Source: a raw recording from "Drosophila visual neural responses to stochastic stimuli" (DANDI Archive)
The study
The authors image neurons of the motion-detection circuit in the optic lobe of living Drosophila during visual stimulation. They alter ion channel expression in single cell types to ask how the timing of excitatory and inhibitory inputs bears on the speed tuning of motion detection. Mi4 is an inhibitory medulla input to the direction-selective T4 cells.

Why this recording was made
It is one of a collection of Mi4 recordings; the listed files come from three control flies and three with RNAi against the calcium channel cacophony in Mi4. This is a female control (Mi4_GC6f, no manipulation listed). Mi4 neurons express GCaMP6f, brighter when calcium rises; two-photon excitation at 930 nm. One grey fluorescence panel. The clip is an excerpt: raw frames 1087-1866 of 11577, four averaged per movie frame, about 0.31 s apart, 0 to 59.69 s at the stated 13 Hz (the header's 3 Hz is taken to be an error). Averaging hides faster changes. Frames appear already motion-corrected, so black margins and jumps can occur; contrast is fixed, bleaching uncorrected. Scale and stimulus times are not stored; stripes or uniform flicker are probably stray stimulus light. The frames carry no labels to name structures.

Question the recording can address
Does Mi4 fluorescence change during the clip and, if so, where, when and how similarly across the field?

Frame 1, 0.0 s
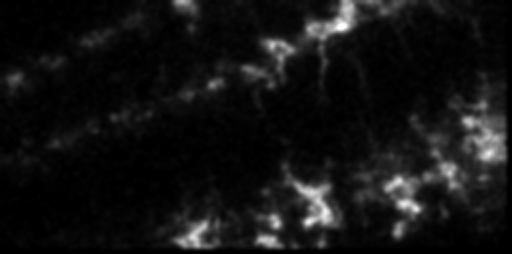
Mi4 neurons are columnar cells of the medulla, repeated roughly once per point in visual space. Each runs through the neuropil with arbors at separate depths. In other work, Mi4 is GABAergic, depolarizes to light increments with slow, sustained responses, and inhibits T4 dendrites in layer M10 on one flank of their receptive field. Its delay relative to faster excitation helps make T4 direction- and speed-selective. Calcium entering through voltage-gated channels such as cacophony normally couples Mi4 depolarization to GABA release, so GCaMP6f reports this step, slowed by the indicator. This control fly provides the intact reference for cacophony knockdown.

The frame catches this layered architecture: clumped, branched, varicose arbors form two bands, separated by a sparsely labelled zone. Thin neurites leave arbors in one band and head toward the other, as expected of columnar axons, although most fade as they leave the optical section. A fainter beaded row continues the first band, and another runs roughly parallel. Which band is proximal, near T4, cannot be settled here. Brightness differs greatly between arbors, but indicator level, membrane density and focus contribute as well as calcium, so one frame gives a baseline, not an activity level.

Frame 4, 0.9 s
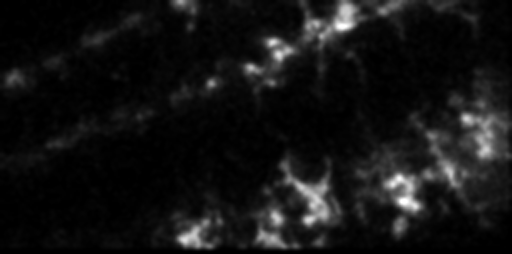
The Mi4 arbors are probably moving slightly through the optical section as the living brain shifts, so this interval reveals more about their three-dimensional branching than about their calcium. In the band with the larger clumps, the central arbor gains a clear second arm and becomes a fork opening toward the other band. In that opposite band, a process emerges from the outer side of an arbor while its inward neurite fades, and the long neurite beside it shrinks to a short curved stretch. These changes build over several frames, with most of the difference by 0.9 s. Calcium alone could brighten or dim a branch, but it would not easily redraw outlines across both bands at once.

The broad arbor at the lateral edge of the labelled band dims and narrows, while its neighbours hold steady or brighten slightly. Local calcium decline could contribute, but its changing shape favours loss of focus. No shared Mi4 calcium rise is evident.

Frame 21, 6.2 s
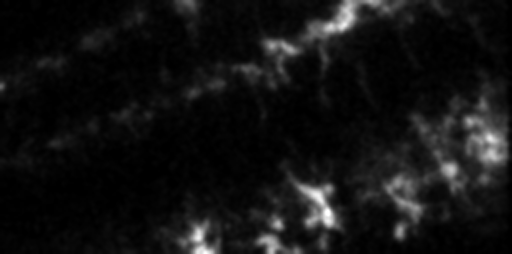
Mi4 calcium probably falls and then rises again in many arbors before the tissue moves. From 0.9 to about 3 s the arbors keep their outlines, yet the arbor at the end of the parallel row drops to about half, the arbor at the far end of the fork's band loses about a third of its signal and a distant bead fades further. Between 4.6 and 5.2 s these brighten together in both bands, the first two about 2-fold and 1.5-fold, along with opposite-band arbors. About a third of the labelled area rises by over 20% and almost none falls. The fork, the looped cluster and the arbor beside the beaded row hold steady, so the rise is widespread but not uniform. Kept outlines favour calcium over focus, though slight tilt could still contribute. In other work, active behaviour raises Mi4 baseline activity, so arousal before a movement is a plausible cause.

A different depth then enters the optical section, starting by 5.8 s and clearest at 6.2 s, probably because the brain moved. The fork loses its second arm, the looped cluster becomes a thin, dim branch and inward neurites strengthen. These reverse the changes of the first second, supporting reversible tissue movement.

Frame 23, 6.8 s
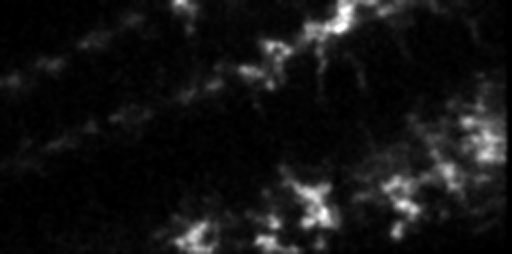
The Mi4 arbors are still largely displaced after the abrupt shift at 6.2 s and only begin to slide back. A blank motion-correction margin beside the lateral arbor at 6.5 and 6.8 s independently supports brain movement. The central fork's short second arm lengthens slightly by 6.8 s, while its main stem breaks into several lobes. In the opposite band, the long inward neurites fade along their outer ends as the arbors they leave become fuller and more knotted. A fast displacement with slower recovery would fit a brief movement of the fly followed by relaxation of the brain, though the cause is not visible.

The looped cluster near the lateral arbor regains two varicosities on its thin branch by 6.5 s, as the round varicosity on the neighbouring neurite dims and loses its outline. These opposite changes coincide with redrawn branches elsewhere, favouring refocusing. The arbors at the far end of the fork's band and at the end of the parallel row stay as bright as they became before the shift, so a raised Mi4 calcium level may persist in them, although the redrawn outlines prevent a clean test.

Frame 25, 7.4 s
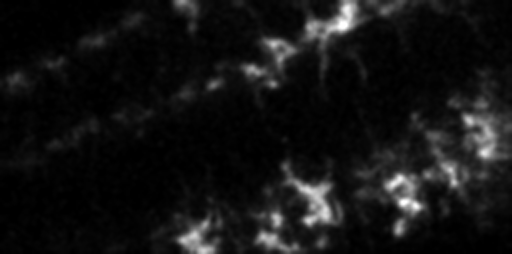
The Mi4 arbors appear to settle back near the depth they occupied before the 6.2 s shift, with most of this return falling after 7.1 s. The central fork sharpens into a thin main stem with two slender arms, and the lateral arbor resolves from a broad clump into a narrow, curved process, much as it narrowed early in the clip. In the opposite band, a faint process reappears on the outer side of an arbor while its inward neurite becomes thinner and crisper. Finer outlines in both bands at once suggest that the tissue is now moving less, so the recovery lasts at least 1.2 s in all.

The looped cluster closes its ring and brightens, while the swelling on the neighbouring neurite narrows and dims, as refocusing would produce. The return to depth does not return every arbor to its earlier brightness, however: the arbors at the far end of the fork's band and at the end of the parallel row remain well above their level at 4 s, and the distant bead is also brighter. With the outlines nearly restored, a Mi4 calcium level still raised after the movement is the likelier explanation.

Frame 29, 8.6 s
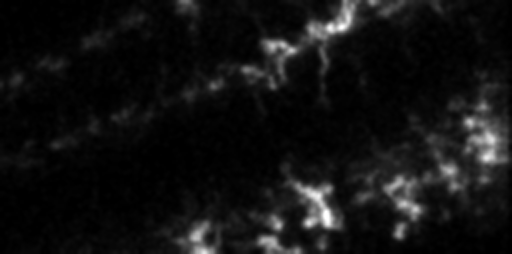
The Mi4 arbors hold one depth for about 0.9 s, then probably shift through the optical section again between 8.3 and 8.6 s. In the still stretch up to 8.3 s, the fork keeps both arms and the looped cluster stays bright, but the arbor at the far end of the fork's band, the distant bead and an opposite-band arbor lose some of the brightness they had gained around the first movement. A Mi4 calcium rise that decays slowly after movement would look like this; the change is small, so focus drift remains possible.

At 8.6 s the fork loses its second arm and its fine side branch, while its main stem thickens. In the opposite band, the faint outward process disappears, the inward neurite grows longer and crisper, and its curved neighbour almost vanishes. The looped cluster thins and dims, the neighbouring neurite breaks into rounded swellings, and the lateral arbor broadens. Much of this repeats the 6.2 s shift, suggesting a similar but not identical displacement, perhaps from another movement of the fly. The cluster dims while losing its shape, which favours defocus. Unlike the 6.2 s shift, this one has no new brightening before it.

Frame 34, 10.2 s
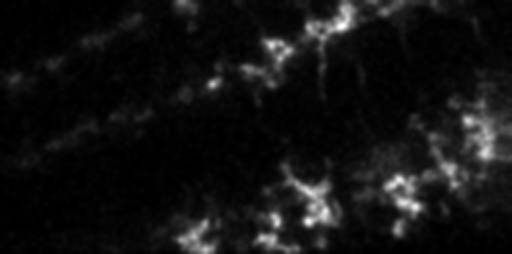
The Mi4 arbors probably drift back through the optical section after the 8.3-8.6 s displacement, more gradually than after the first: 1.5 s on, the recovery still looks incomplete. From 9.2 s the central fork's main stem divides into lobes, and by 10.2 s its second arm reappears only as a short, faint tip. The looped cluster regains its ring and brightens, and the neighbouring neurite becomes a continuous thin branch instead of separate swellings. In the opposite band, the inward neurite thins and its faint curved neighbour returns. A fast shift followed by slow return again fits brief fly movement and tissue relaxation.

One varicosity at the start of that band's beaded row brightens, most clearly from 9.8 s, while the beads beyond it stay dim. Its compact shape changes little, so local calcium entry is possible, but a small swelling moving into focus would look the same. The other arbors do not brighten with it, so no shared Mi4 response is evident.

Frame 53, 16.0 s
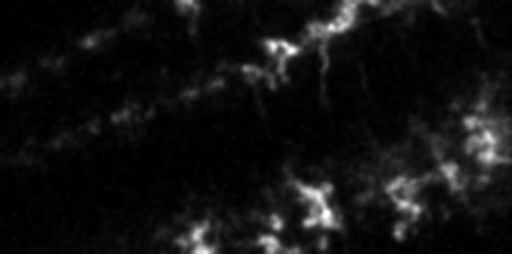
Mi4 calcium probably falls across many arbors in still tissue and then rises again shortly before the next movement. The arbors finish recovering by 11.1 s and keep nearly the same outlines through 15.1 s. During this, the arbor at the end of the parallel row falls to less than half, and the far-end arbor, the loops at the fork's base and the distant bead dim with it, while the fork and the looped cluster barely change. From about 14.8 s the same arbors brighten together, joined by the arbor beside the beaded row and another opposite-band arbor. By 15.7 s a third of the labelled area is over 20% brighter, with the fork still keeping its first arm. This repeats the rise before the 6.2 s shift and suggests an arousal-linked signal that precedes movement.

The varicosity at the start of the beaded row behaves separately: it stays bright at 11.1 s but dims by 12.0 s while nearby arbors change little, so a local calcium transient of one to two seconds is plausible.

Between 15.7 and 16.0 s the tissue probably shifts: the fork loses its second arm, its first arm fades and its stem thickens, and the looped cluster thins.

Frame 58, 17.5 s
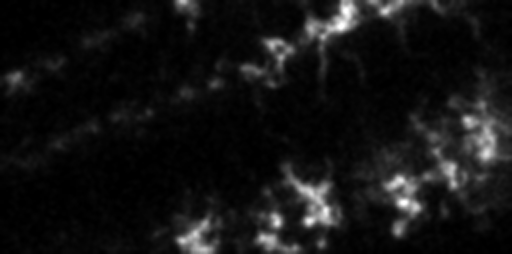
The Mi4 arbors probably relax back gradually through the optical section after the 15.7-16.0 s shift. The central fork begins to regrow its long first arm by 16.6 s, and its second arm is only a faint tip by 17.5 s, so recovery looks incomplete. In the opposite band, the inward neurite thins and shortens, a faint curved neighbour returns, and a compact arbor opens into a small ring. The same sequence after each displacement strengthens the case for brief fly movement followed by tissue relaxation.

Several arbors brighten from about 16.9 to 17.5 s in both bands: the far-end arbor, the distant bead of the parallel row, the neurite beside the looped cluster and, most strongly, an opposite-band arbor on the lateral side, which nearly doubles. A Mi4 calcium rise shared by these columns is plausible around a movement, but the tissue is still sliding, so refocusing cannot be excluded. The arbor beside the beaded row dims over the same interval, and another bead of the parallel row fades from 16.3 s, so the change is not the same in every column. The looped cluster brightens stepwise, mostly in two varicosities, as it refocuses.

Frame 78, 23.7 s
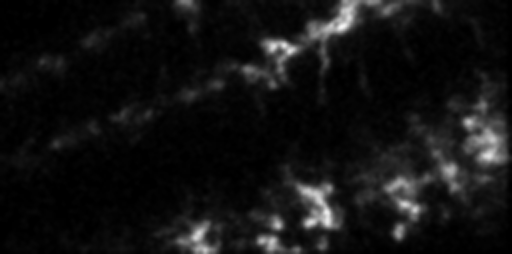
Mi4 calcium probably decays across many arbors once the tissue is still, then rises again before the next movement. First, a brief second displacement occurs at 18.2 s: the fork had its arms back at 17.8 s, loses the second and most of the first within one frame, and regains them by about 19.1 s. From 19.4 to 21.5 s outlines hold while the arbor at the end of the parallel row falls to about a third, the far-end arbor also dims strongly, and the distant bead fades to about half. The fork and looped cluster change little, so focus alone fits poorly.

From 22.2 s the far-end arbor and opposite-band arbors brighten again, followed by the arbor at the end of the parallel row. By 23.1 s over a quarter of the labelled area is at least 20% brighter while the fork still has both arms. This is the third such rise about a second before a displacement, which favours an arousal-linked change in Mi4 over chance refocusing.

Between 23.1 and 23.7 s the tissue probably shifts: the fork's arms fade, the cluster dims and the lateral arbor broadens. A blank motion-correction margin appearing beside the lateral arbor independently supports brain movement.

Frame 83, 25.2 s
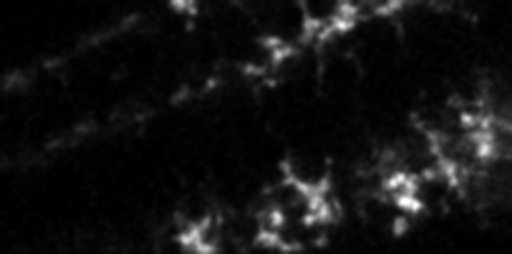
The Mi4 arbors stay displaced for about 0.9 s, then probably slide back through the optical section mainly between 24.6 and 25.2 s. This return starts late and is fairly quick, so the slow relaxation seen after earlier shifts is not a fixed property of the tissue; the fly may have held its posture before releasing it.

As the tissue returns, the central fork regains its first arm by 24.9 s and a faint second tip by 25.2 s. In the opposite band, the thick arbor opens into lobes and its outward process reappears, while the inward neurite thins. The neurite beside the looped cluster changes from a rounded swelling into a continuous thin branch. The cluster's varicosities brighten and the lateral arbor dims and breaks into compact spots, as in earlier recoveries, which favours refocusing for those two.

The arbors at the far end of the fork's band and at the end of the parallel row, the loops at the fork's base and the distant bead all end brighter at 25.2 s than before the shift began. As the resting outlines are back by then, Mi4 calcium is probably still raised in these columns after the movement.

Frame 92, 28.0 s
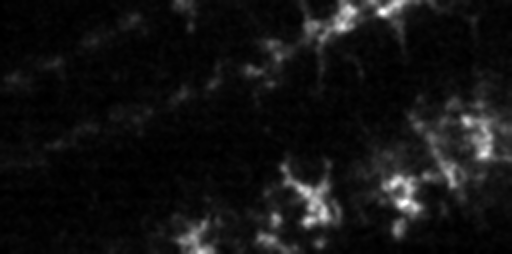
Calcium probably changes in opposite directions in different Mi4 columns as visual stimulation changes. Between 26.5 and 26.8 s the dark background doubles in brightness and fine horizontal stripes appear across it, most likely stray light from the stimulus screen. Within one to two seconds the opposite-band arbor beside the beaded row falls to about half, as do the smaller arbor next to it and the loops at the fork's base. Over the same time an opposite-band arbor on the lateral side nearly doubles and its long inward neurite comes up with it.

All these arbors keep their outlines, and the fork and looped cluster lose less than a tenth of their signal, so this is not a displacement, and the stray light is far too weak to account for changes of this size or for any dimming. Mi4 responds to light increments in other work, and each columnar cell views about one point in space, so a pattern that brightens one point and darkens another could split neighbouring columns this way. Lateral inhibition is another possibility. What was shown is not stored, and some slow tilt could add to the change, but its timing makes this the best evidence so far for a visual Mi4 response, one that differs between columns.

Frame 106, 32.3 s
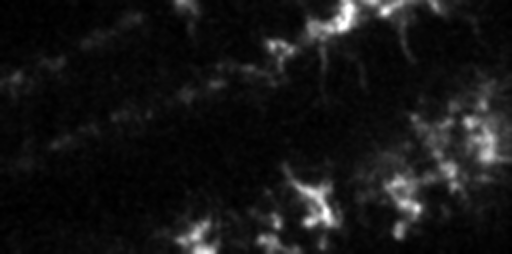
The opposite changes that began near 27 s persist, so Mi4 columns appear to hold new calcium levels rather than give a brief response. From 28.0 to 31.4 s outlines stay constant: the arbor beside the beaded row and the loops at the fork's base remain dim, while the lateral-side opposite-band arbor remains about twice as bright as before the stray light appeared. In other work, Mi4 responses are sustained, which fits. The neurite beside the looped cluster also fades along its thin upper part, by local calcium decline or slight drift.

At about 31.7 s the background stripes weaken, probably because the stimulus changed. By 32.0 s, with the fork and looped cluster still intact, the distant bead, the arbors at the end of the parallel row and at the far end of the fork's band, and the arbor beside the beaded row brighten together, as does another opposite-band arbor. About a third of the labelled area rises by over 20%, so the signal is widespread and probably calcium.

Only then, by 32.3 s, does the tissue shift abruptly: the fork loses its second arm, the cluster dims, and opposite-band arbors thicken as their inward neurites lengthen. The fly may be reacting to the same stimulus change.

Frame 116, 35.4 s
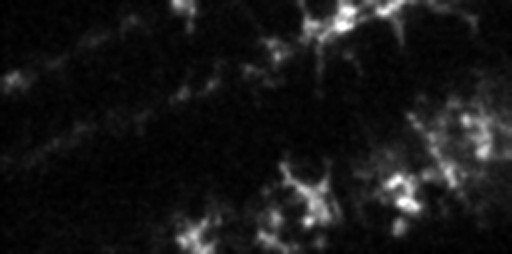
The Mi4 arbors probably stay displaced for about 2.5 s, creeping only slightly, then slide most of the way back between 34.8 and 35.4 s. This resembles the delayed return near 25 s and fits a posture that the fly held and then released, rather than passive relaxation alone.

With the return, the central fork's slender second arm reappears, the opposite-band arbor opens and regains its outward process, and the neurite beside the looped cluster becomes a continuous beaded line. The cluster's two varicosities brighten as the lateral arbor dims, as in the earlier recovery, so refocusing explains this better than calcium.

Many arbors stay raised throughout this phase of weak background stripes. The arbor at the far end of the fork's band, the one at the end of the parallel row, the distant bead and the opposite-band arbor above the fork climb or stay high in 32.3-34.5 s and remain well above their level at 31 s after the return, when their outlines can again be compared. The arbor beside the beaded row loses its ring at the return but is also still brighter than before. A sustained Mi4 calcium rise, driven by the stimulus, by arousal or by both, fits better than displacement alone.

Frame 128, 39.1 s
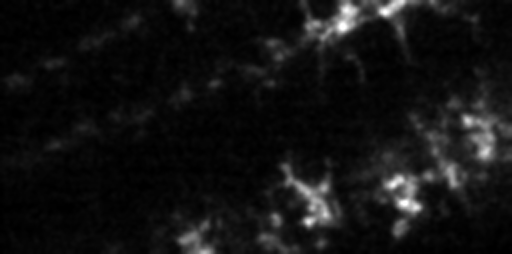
Calcium probably falls in many Mi4 columns as the visual stimulus changes back. The fork keeps both arms and the looped cluster stays close to its settled brightness, so there is no large displacement. Meanwhile, the arbor at the far end of the fork's band, the opposite-band arbor beside the beaded row and the arbor at the end of the parallel row dim by about a third to a half with their outlines kept. The distant bead loses two thirds of its signal, mostly between 36.6 and 37.8 s. The background stripes return at about 36.6-36.9 s, in the middle of this decline and about 5 s after they weakened, which suggests alternating stimulus phases.

The decline starts slightly before the stripes return in the far-end arbor and the arbor beside the row, so it may also include decay after the movement. In other work, active behaviour raises Mi4 baseline activity and octopamine increases its excitability, so waning arousal could lower calcium here. A fall confined to some columns, with the fork and cluster nearly unchanged, shows that whatever drives it does not act equally everywhere. The neurite beside the cluster also fades along its upper part, and slow tilt remains a smaller possibility.

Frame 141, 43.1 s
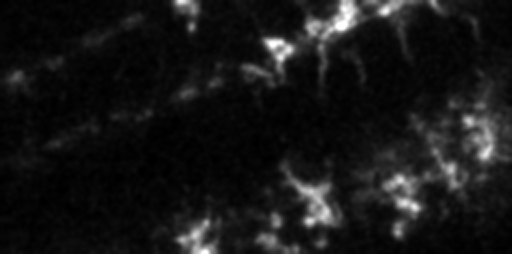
Calcium probably rises in many Mi4 columns, the strongest such signal so far. The arbors keep their outlines and the dim ones stay dim through 41.5 s, when the background stripes weaken again. Over the next second, by 42.5 s, the opposite-band arbor beside the beaded row brightens almost 3-fold with its lobes still in place. The arbor at the end of the parallel row more than doubles, and the far-end arbor and the loops at the fork's base gain over half. The fork keeps both arms and, like the looped cluster, hardly changes; the lateral-side opposite-band arbor also does not rise. About a third of the labelled area brightens by over 20% and almost none dims, so the response is widespread but differs between columns.

This follows the second weakening of the stripes, as at 31.7 s, so a visual response is likely. Mi4 prefers light increments in other work, and columns viewing brighter parts of a pattern would respond most. Arousal triggered by the stimulus could add to it.

The tissue shifts only afterwards, between 42.8 and 43.1 s: the fork's second arm fades, the cluster dims, the inward neurite strengthens and the brightened arbor gains a stalk. Movement cannot explain the earlier rise.

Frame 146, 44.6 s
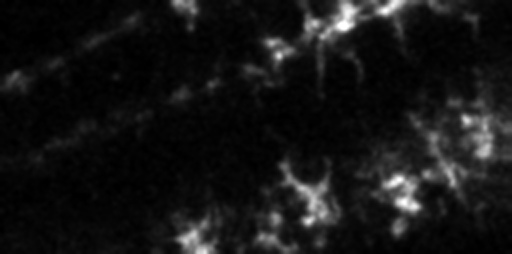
The Mi4 arbors probably stay displaced until about 44.0 s, then slide back through the optical section between 44.0 and 44.6 s, another held-then-released movement. With the return, the fork's slender second arm reappears, the curved neurite in the opposite band sharpens, and the neurite beside the looped cluster changes from a rounded swelling into a thin continuous process. The cluster's varicosities brighten as the lateral arbor dims slightly, the opposite changes seen in earlier recoveries, which favours refocusing over calcium.

The return also tests the calcium rise that began before the movement. The opposite-band arbor beside the beaded row declines steadily from 43.1 s, while the tissue is still displaced, and loses its stalk with the return. At 44.6 s, with the resting outlines back, it is still nearly twice as bright as at 41.5 s, and the arbors at the far end of the fork's band and at the end of the parallel row are also still raised. The rise therefore outlasts the displacement, as a decaying Mi4 calcium response would. The distant bead peaks later, at 44.0-44.3 s, which could be calcium or a bead crossing focus.

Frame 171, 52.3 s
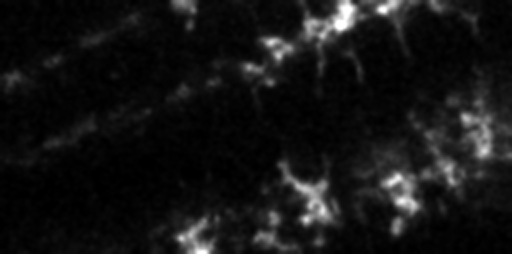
Calcium probably falls and then rises again in many Mi4 columns, in step with the alternating stimulus. The opposite-band arbor beside the beaded row, the arbor at the end of the parallel row and the arbor at the far end of the fork's band dim from 44.9 s, mostly by 48.6 s, and stay dim through 51.4 s. The background stripes return at about 46.8 s, within this decline, and weaken again at about 51.7 s. By 52.3 s all three arbors brighten together, the first two about 2-fold, while the fork's stem and the looped cluster barely change. Outlines are kept, and the varicosities beside the row also brighten.

This is the third time that the stripes weaken and the same arbors rise within about a second, which makes a visual Mi4 response likely. Arousal triggered by the stimulus, with uneven effects on columns, could contribute. The fork still has its first arm at 52.3 s, so no large displacement has occurred, although a thin neurite appearing below the varicosities leaves room for a small tilt. The fork and cluster do not share the response, and the lateral-side opposite-band arbor that brightened near 27 s simply stays bright.

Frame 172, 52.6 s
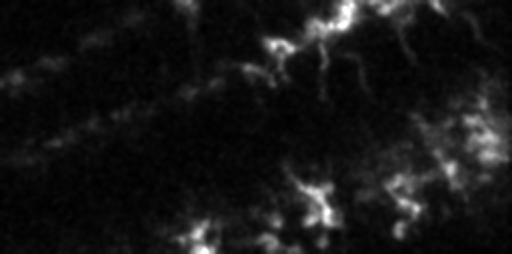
The Mi4 arbors probably shift abruptly through the optical section within about 0.3 s, repeating the signature of earlier displacements. The fork loses the last of its second arm and its first arm fades, while its stem thickens and its small basal loop opens into separate lobes. The looped cluster dims into a thinner branch as the lateral arbor broadens. In the opposite band, the inward neurite lengthens, and the arbor beside the beaded row becomes a compact ring with a stalk, as it did at 43.1 s.

The brightening at 52.3 s came before any of this redrawing, so it is probably calcium and not the first phase of the movement. As at 32.3 and 43.1 s, the displacement follows a weakening of the background stripes, here by about 0.9 s, which suggests that the fly reacts to the stimulus change; its behaviour is not visible. During the shift itself the arbors change unequally: the far-end arbor does not brighten further, and the one at the end of the parallel row dims, as expected when different depths enter the section.

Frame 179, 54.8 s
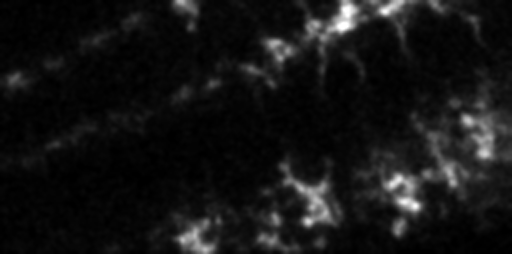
The Mi4 arbors probably move a little further through the optical section at 52.9 s, then return in two steps. A blank motion-correction margin beside the lateral arbor at 52.9-53.8 s supports real brain movement. The central fork's first arm is shortest at 52.9 s, recovers partly by 53.5 s, stays there until 54.5 s and reaches nearly its resting length at 54.8 s, when its second arm is a faint tip. The fly may have held part of its posture before releasing it, as after the previous two shifts.

The looped cluster's varicosities brighten from 53.2 s as the lateral arbor narrows into compact spots and the neurite between them becomes a continuous process, which again favours refocusing over calcium there.

The arbors that brightened at 52.3 s remain raised at 54.8 s: the one at the end of the parallel row brightens and gains a small bead, the far-end one opens into a loop, and the one beside the beaded row loses its stalked ring but is still clearly brighter than at 51 s. The distant bead is raised too. Their different courses include refocusing, but a Mi4 calcium rise that persists in this phase of weak stripes fits them all.

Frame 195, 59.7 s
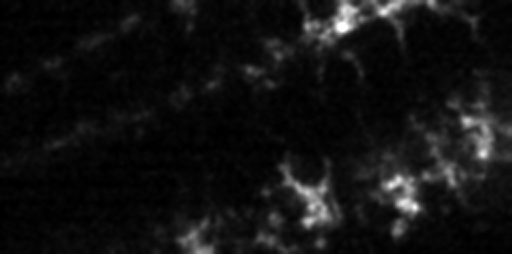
Mi4 calcium probably falls again in the same columns as the stimulus phase changes. The fork keeps its first arm and its second becomes clearer, while the looped cluster stays bright. Meanwhile, the arbor beside the beaded row loses over half its signal with its lobes still recognizable, the arbor at the end of the parallel row and the distant bead lose about half or more, and the far-end arbor about a third. The background stripes return at about 56.6-56.9 s, during this fading, as they did near 36.6 and 46.8 s. The curved neurite sharpens and the neurite beside the cluster loses its upper part, so slow drift or tilt contributes.

The fading begins before the stripes return, so waning arousal after the movement may add to a visual effect. Bleaching alone fits poorly, since these arbors brightened again after earlier fades and the fork holds steady.

The lateral-side opposite-band arbor that brightened near 27 s is still bright at the end, and the arbor beside the row is back at the low level it first reached then. Across the clip, Mi4 thus shows a widespread but unequal signal that rises and falls with stimulus phase and movement, together with a lasting difference between columns.

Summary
Mi4 neurons are columnar, GABAergic medulla cells that synapse on T4 dendrites (PMC5435463, PMC8891015). In other work they depolarize slowly to light increments and give T4 a delayed input that helps set direction and speed selectivity. GCaMP6f reports the calcium that couples their depolarization to release. Here, Mi4 arbors form two bands joined by thin neurites.

Three processes overlap. The brain moves: the arbors are redrawn together at about 6.2, 8.6, 16.0, 18.2, 23.7, 32.3, 43.1 and 52.6 s, and return each time. Many arbors in both bands also brighten together shortly before most of these shifts, at about 4.6-5.2, 14.8-15.7, 22.2-23.1, 31.7-32.0, 41.5-42.5 and 51.7-52.3 s, and fade over seconds once the tissue is still. Finally, stray light with stripes appears at about 26.8 s, after which strong and weak stripes alternate every 5 s. At its onset some arbors fall to half and one nearly doubles; the latter stays bright to the end.

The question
Yes, Mi4 fluorescence changes, widely but unequally. Before most shifts about a third of the labelled area rises by over 20%, while the fork and looped cluster stay nearly constant. The arbor beside the beaded row shows this best: it halves after 26.8 s, then rises almost 3-fold between 41.5 and 42.5 s with its outline kept. Kept outlines before the shifts favour calcium; changes during shifts are mostly refocusing. After 26.8 s arbors brighten when the stripes weaken and fade around their return. Two other flies of the collection, both with cacophony knockdown, show the same phase relation, while a third does not. Slight tilt could contribute, the stimulus itself is unknown, and one control clip cannot show cacophony's effect.

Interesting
1. The rise precedes most movements by roughly 0.3-1.5 s, even before the stray light appears. In other work, active behaviour and octopamine raise Mi4 activity, so arousal may reach Mi4 before the fly moves. Confidence is moderate in the timing and low in the cause. Filming the legs and blocking octopamine would test it.

2. Neighbouring columns take opposite, lasting levels when the stray light appears. They may view brighter and darker parts of a pattern, or inhibit one another. Confidence in a visual origin is moderate, as the onset occurs once. Stimulus logs, receptive-field mapping and a calcium-insensitive red marker would test it.

3. The last three shifts each follow a weakening of the stripes by about 0.6-1.5 s, whereas the return of the stripes is followed by none. The fly may react to one stimulus phase, so visual and movement-linked Mi4 signals are mixed. Confidence is moderate, with three cases. Comparing trials with and without movement would separate them.

